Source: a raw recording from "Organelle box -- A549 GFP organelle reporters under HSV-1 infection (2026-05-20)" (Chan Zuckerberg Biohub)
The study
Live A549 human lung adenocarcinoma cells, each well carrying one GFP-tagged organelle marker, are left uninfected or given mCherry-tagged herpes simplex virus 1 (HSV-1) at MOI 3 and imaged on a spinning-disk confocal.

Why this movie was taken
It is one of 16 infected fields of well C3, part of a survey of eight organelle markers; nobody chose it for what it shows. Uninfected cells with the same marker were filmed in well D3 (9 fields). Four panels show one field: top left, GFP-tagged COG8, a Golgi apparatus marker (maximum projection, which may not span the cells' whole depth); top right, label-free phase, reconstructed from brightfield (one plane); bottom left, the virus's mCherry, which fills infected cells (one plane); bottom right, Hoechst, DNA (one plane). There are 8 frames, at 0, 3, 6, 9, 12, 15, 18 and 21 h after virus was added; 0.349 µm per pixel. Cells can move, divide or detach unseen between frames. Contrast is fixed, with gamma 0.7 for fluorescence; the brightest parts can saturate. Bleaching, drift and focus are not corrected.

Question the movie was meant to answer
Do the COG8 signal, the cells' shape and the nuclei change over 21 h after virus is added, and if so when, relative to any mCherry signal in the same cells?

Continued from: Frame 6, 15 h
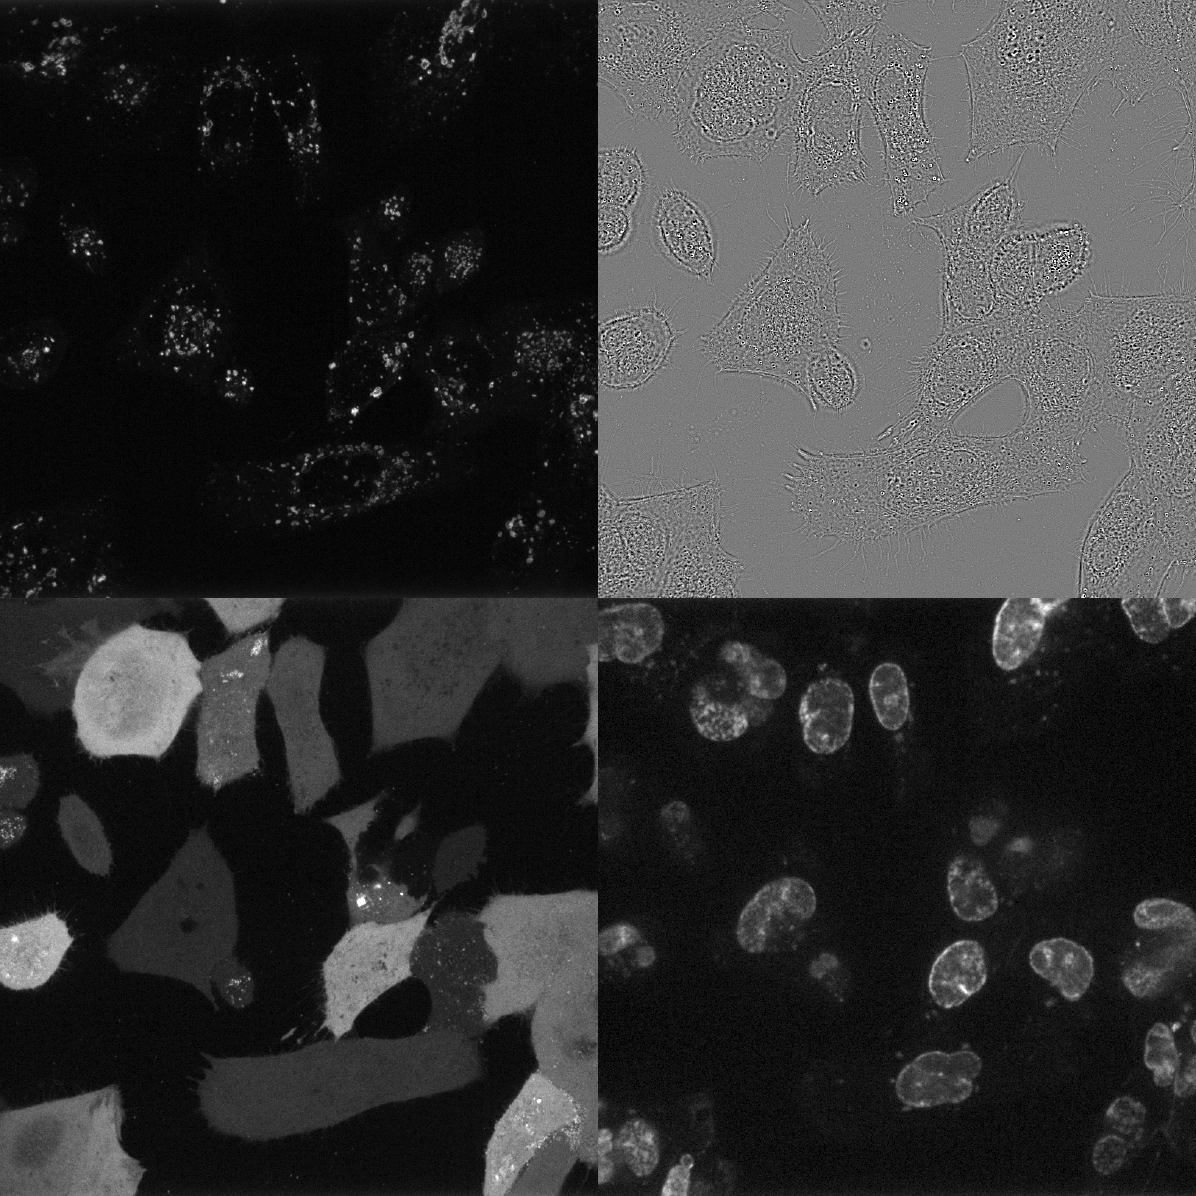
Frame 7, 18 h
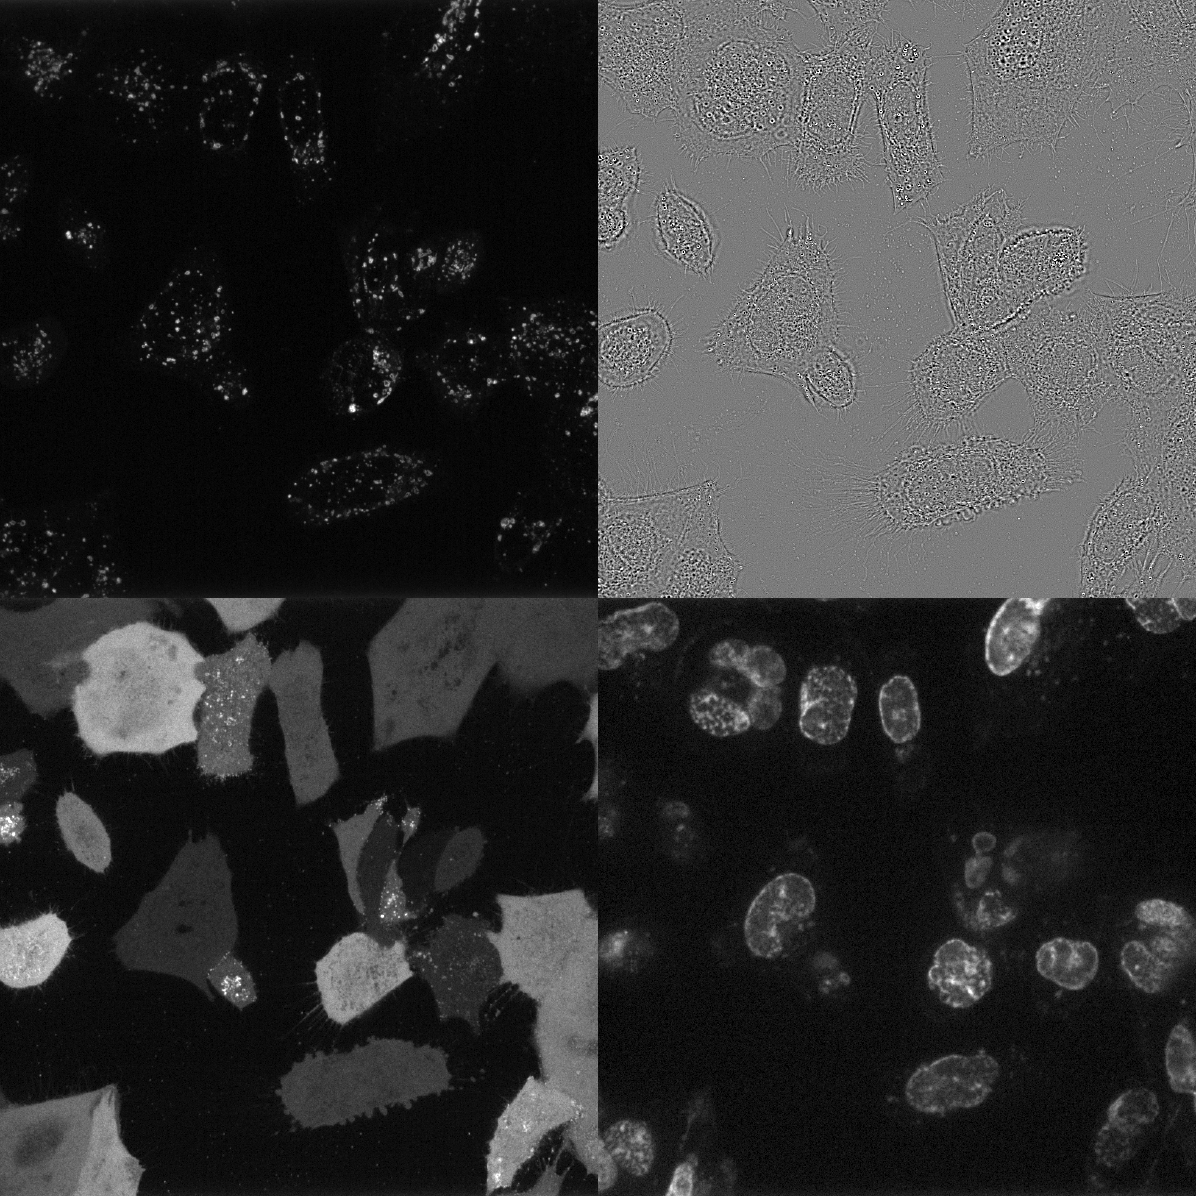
Infection is now in a late phase of contraction and nuclear remodelling rather than spread. The large lower cell has pulled in at both ends, reversing its earlier broadening and leaving fibres behind a scalloped edge. The bright formerly elongated cell has rounded into a compact polygon, also trailing fibres. Their neighbours have separated further, probably as adhesions and actin tension are altered.

COG8 is still punctate, not diffuse. Puncta continue to encircle the nuclei of the upper-middle pair, as they have since about 12 h, and now do so in the triangular cell, whose clustered puncta have spread although its mCherry remains low. In the lower cell, more of them lie over the nucleus. Fragmented Golgi can therefore stay perinuclear, and reporter level does not set dispersal.

Chromatin is becoming coarser: the formerly elongated cell's is clumped, and the left upper-middle nucleus has gone from a rim to dense speckles, while its right neighbour keeps a smooth rim. In the central group the oval nucleus now appears as irregular patches, which could mean collapse, but overlapping cells and focus prevent a firm reading. Reporter granules have multiplied in the left upper-middle cell, perhaps vesicular or aggregated mCherry. In the large upper-right cell, reporter-excluding bodies gather beside the nucleus, probably vacuoles.

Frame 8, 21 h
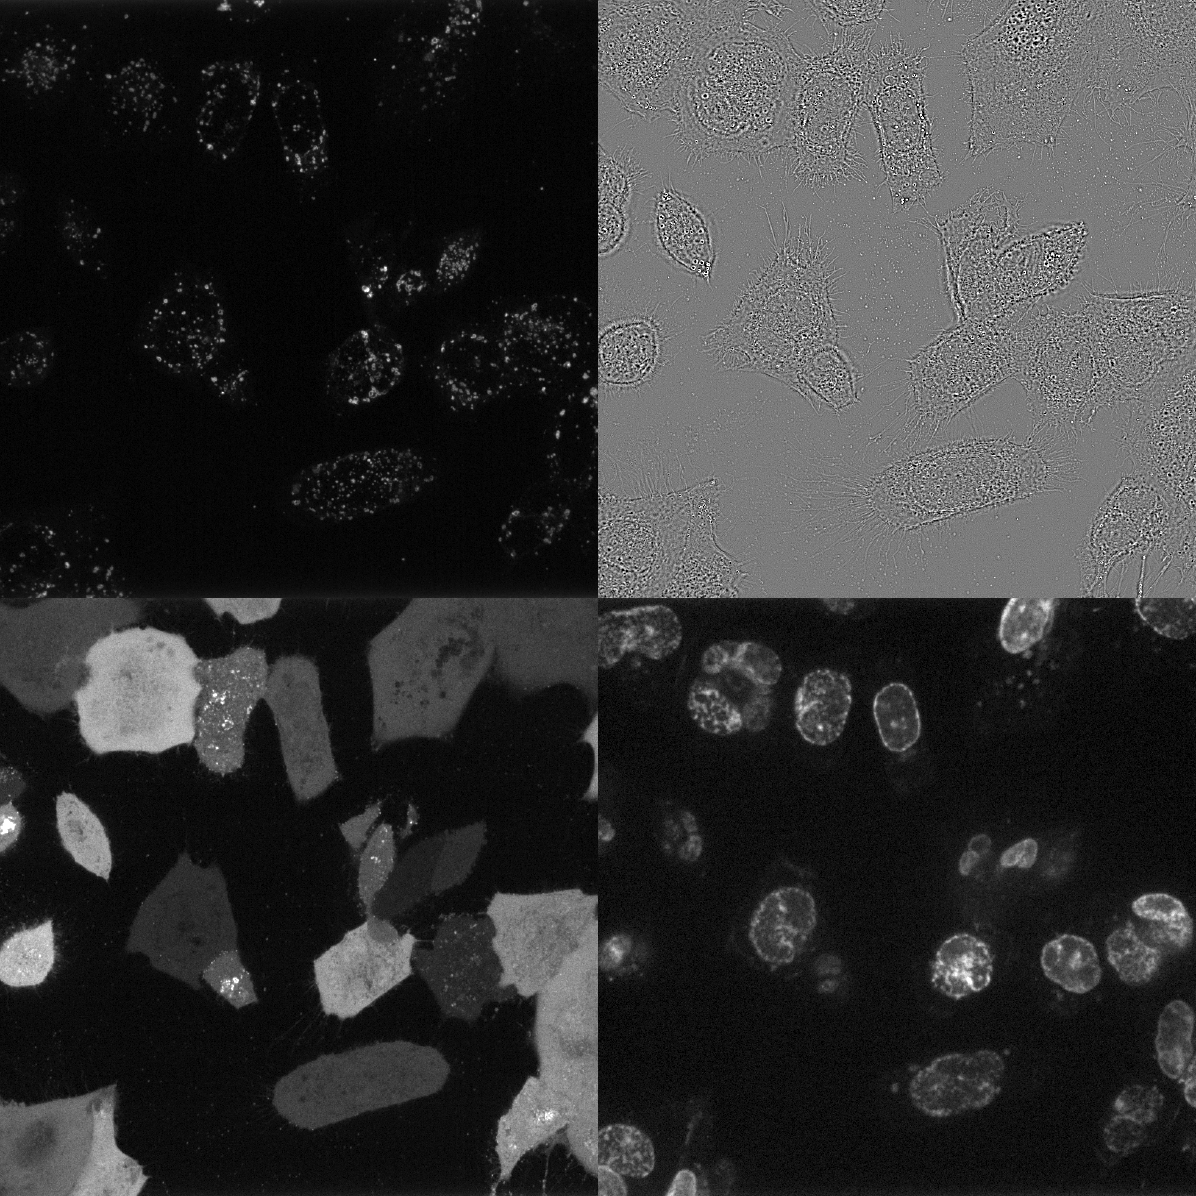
Infection has settled into a late, slower phase: the Golgi keeps fragmenting, but most cells hold together. The last large COG8 remnants in the formerly elongated cell have mostly become smaller puncta, and the small spindle-shaped cell at left has lost its bright cluster. More puncta in the large lower cell now lie over its nucleus. COG8 remains punctate, so the tether probably stays on membrane, and no compact Golgi re-forms.

Retraction has nearly stopped in the lower cell, whose scalloped edge is smooth again, while the triangular cell pulls in modestly. Most cells retain mCherry, arguing against widespread lysis. Reporter granules have enlarged in the left upper-middle cell, probably by fusion or aggregation, and the upper-right cell's probable vacuoles have grown into a perinuclear cluster.

Five nuclei followed from the start now look about 35–60% larger in this plane than at 0 h, fitting expanding replication compartments, though flattening could contribute. In the central group the spotted cell's nucleus is no longer visible, and a smooth, granular spindle lies where a reporter-poor cell lay at 18 h. The spotted cell may have collapsed, left the plane or merged with a neighbour; the frames do not decide.

Overall, the order of reporter and Golgi change differs between cells. In two uninfected fields the cells divide, close their gaps and mostly keep compact Golgi.

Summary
COG8 is part of a Golgi tether, and microtubules and dynein normally gather its membranes beside the nucleus. At 0 h most of these A549 cells held such clusters, though two had Golgi around the nucleus. No mCherry was detectable. By 3 h cells had begun to retract, and two carried traces of mCherry; one of them already had COG8 in pieces.

At 6 h mCherry was obvious but uneven. Some nuclei developed Hoechst-poor domains edged by chromatin, probably viral replication compartments, and COG8 broke into blobs and rings in several of the same cells. Two upper-left cells probably fused. Reporter reached most cells by 9 h and the slowest by 12–15 h, while COG8 became fine puncta. By 21 h no compact Golgi was evident. COG8 stayed punctate, so the tether probably remained on membrane.

Cells kept contracting and sometimes re-spreading, and followed nuclei looked larger. Most cells retained mCherry, arguing against widespread lysis. In other studies HSV-1 scatters the Golgi [PMC5572415], and its replication compartments marginate chromatin and enlarge nuclei [PMC6832731].

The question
All three features changed. Retraction began by 3 h, when only two cells had trace reporter; the blebbed, retracting upper-right cell had none. Nuclear and COG8 changes became widespread at 6 h. Their order relative to reporter varied: the large lower cell's COG8 loosened at 9 h before its mCherry was detectable, whereas the upper-left corner cell had a trace at 12 h and kept its long COG8 strand until 15 h. Dispersal did not follow brightness: a bright cell stayed compact at 9 h.

Comparison with well D3 supports an effect of infection. In two uninfected fields cells divided and closed their gaps, reaching about 99% cover, and most COG8 stayed in large clusters. Here cover fell from 87% to about 65%, and large COG8 clusters disappeared; two other fields of this infected well changed similarly, with retraction clear mainly by 6 h. This is one infected and one uninfected well, and whether controls received a mock inoculum is unknown. Three-hour sampling, reporter sensitivity, uncertain tracking and single-plane nuclei limit ordering.

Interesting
1. COG8 bodies looked ring-like in several cells from 6 h, before finer puncta prevailed. Golgi cisternae may swell or curl before vesiculating; swollen cisternae are reported in HSV-1-infected neurons [PMC5572415]. One cell's perinuclear Golgi already had ring-like elements at 0 h. I am confident of the rings and less sure of the sequence. Some puncta could be COG8-bearing vesicles, which exist in uninfected cells [PMC4935880]. Faster imaging with cis- and trans-Golgi markers, plus correlative electron microscopy, could test it.

2. Puncta encircled both upper-middle nuclei from about 12 h rather than scattering freely, and the triangular cell's by 18 h. Golgi fragments may follow remodelled microtubules; HSV-1 ICP0 disrupts the microtubule network in other cells [PMC2882321]. I am confident of the layout, but the mechanism is a guess, and two cells had perinuclear Golgi at 0 h. Tubulin and centrosome imaging, with nocodazole or dynein inhibition, could test it.

3. Chromatin diverged late: at 18–21 h the right upper-middle nucleus kept a smooth rim, its left neighbour was speckled, and the formerly elongated cell's nucleus was bright and clumped. These may be different infection stages or separate chromatin responses. I am moderately sure, given single planes. Z-stacks with ICP8, a viral replication-compartment marker, and a caspase reporter could distinguish these from early death.

